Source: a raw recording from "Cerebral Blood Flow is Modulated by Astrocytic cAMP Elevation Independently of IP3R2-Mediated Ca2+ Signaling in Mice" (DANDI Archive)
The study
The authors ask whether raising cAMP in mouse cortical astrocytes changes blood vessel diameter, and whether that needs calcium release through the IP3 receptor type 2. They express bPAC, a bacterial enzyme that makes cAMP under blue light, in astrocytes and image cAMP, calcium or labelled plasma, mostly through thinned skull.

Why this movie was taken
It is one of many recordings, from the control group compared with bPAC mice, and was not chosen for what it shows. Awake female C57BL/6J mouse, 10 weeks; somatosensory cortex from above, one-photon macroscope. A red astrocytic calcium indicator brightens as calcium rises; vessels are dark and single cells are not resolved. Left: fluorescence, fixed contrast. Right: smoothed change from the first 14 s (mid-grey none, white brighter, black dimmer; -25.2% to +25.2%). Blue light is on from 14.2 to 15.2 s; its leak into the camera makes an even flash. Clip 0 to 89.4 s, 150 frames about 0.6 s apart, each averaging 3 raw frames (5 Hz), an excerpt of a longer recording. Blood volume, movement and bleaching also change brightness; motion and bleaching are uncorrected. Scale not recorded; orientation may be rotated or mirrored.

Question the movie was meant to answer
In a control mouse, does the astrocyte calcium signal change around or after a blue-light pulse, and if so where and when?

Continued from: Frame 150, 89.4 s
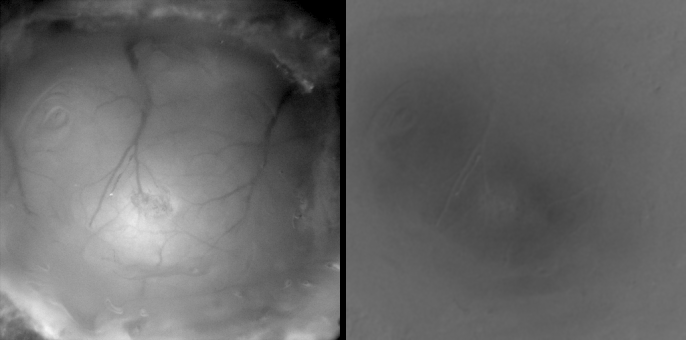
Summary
Astrocytes tile this cortex and can release stored calcium through IP3 receptors; in other work, noradrenaline during heightened vigilance drives near-synchronous rises across the astroglial network (PMC8215280). Here the astrocyte population was quiet until about 9.0 s, then probably raised its calcium together, reaching a plateau 18-20% above average at 13.2-13.8 s, just before the blue pulse. After the camera leak the signal was already declining (8-13% at 15.6 s), and it was nearly back by 17.4 s. Quiet followed at the pre-surge level, apart from a small rise near 47.4 s that stalled. A second surge began at 49.8 s, peaked at 52.8-54.0 s (21-23%) and fell below average by 57.6 s. A third peaked near 73.8-74.4 s at about 5%, but climbed roughly 14 points from a lower start, about 60% of the others. Each surge was broad, with local leads under one frame and uneven recovery but no travelling front resolved at 0.6 s sampling. As each surge fell, the main pial vessels stayed darker than on the way up, fitting extra blood during recovery, although none measurably widened. The quiet level fell only after the second and third surges (from 4-5% to about 8-9% below average, deepest at 10-12% locally); calcium, blood and bleaching cannot be separated there.

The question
Partly answered. Astrocyte calcium very probably changes around the pulse, across most of the exposed cortex, but the rise starts about 5 s before the light, so light did not trigger it. No second rise follows the pulse (15.6-43.8 s). Later surges come some 35 and 57 s after it, are not time-locked and resemble the pre-light event, so spontaneous activity fits best. Comparison recordings agree: the same mouse, quiet at the pulse in another awake trial, surged only at about 27-36 and 70-78 s; two other controls surged at unrelated times; under anaesthesia this mouse showed only a smooth decline of about 7%. A bPAC mouse, by contrast, climbed to about 44% by 16 s, so a strong light response would be visible. The pulse landed on a crest, leak hides calcium at 14.4-15.0 s, and the cells may have been refractory. The quiet trial in this mouse kept a 2-3% tail for about 2 s after the pulse, partly at the rim too. Lingering leak or blue-light photoactivation, known for some red indicators (PMC3586699), could produce it, and an effect of that size could hide here. A faster decline cannot be excluded, although the second surge fell as fast without light.

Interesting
1. The third surge was weaker, peaking about 20 s after the second, whereas the second was full-sized about 40 s after the first. Stores or IP3 receptors may need tens of seconds to recover, or arousal was weaker. Low confidence: in another control a smaller surge was followed about 8 s later by a larger one, and this mouse also made small surges in a trial with long quiet intervals. Test: relate amplitude to interval over long recordings, with pupil and locomotion tracking and a noradrenaline sensor.

2. Cortex on the ring-marked side led the second surge by about 0.4 s, was strongest in the third and dropped early after all three, while astrocytes around the mottled spot stayed raised longest in the second. Input, receptors or clearance may differ locally. Moderate confidence in the pattern, low in the cause. Test: faster sampling over repeat sessions, with two-photon imaging and expression mapping.

3. At the same tissue brightness, the main vessel and its neighbour were darker as each surge fell than as it rose, and they paled briefly at 72.0 s as the third began. Blood may leave and then fill these vessels around arousal events, so part of the fast recovery could be absorption rather than calcium clearance. Moderate confidence in the lag, low in the cause. Test: add haemoglobin-absorption imaging or labelled plasma, with a calcium-insensitive fluorophore as control.

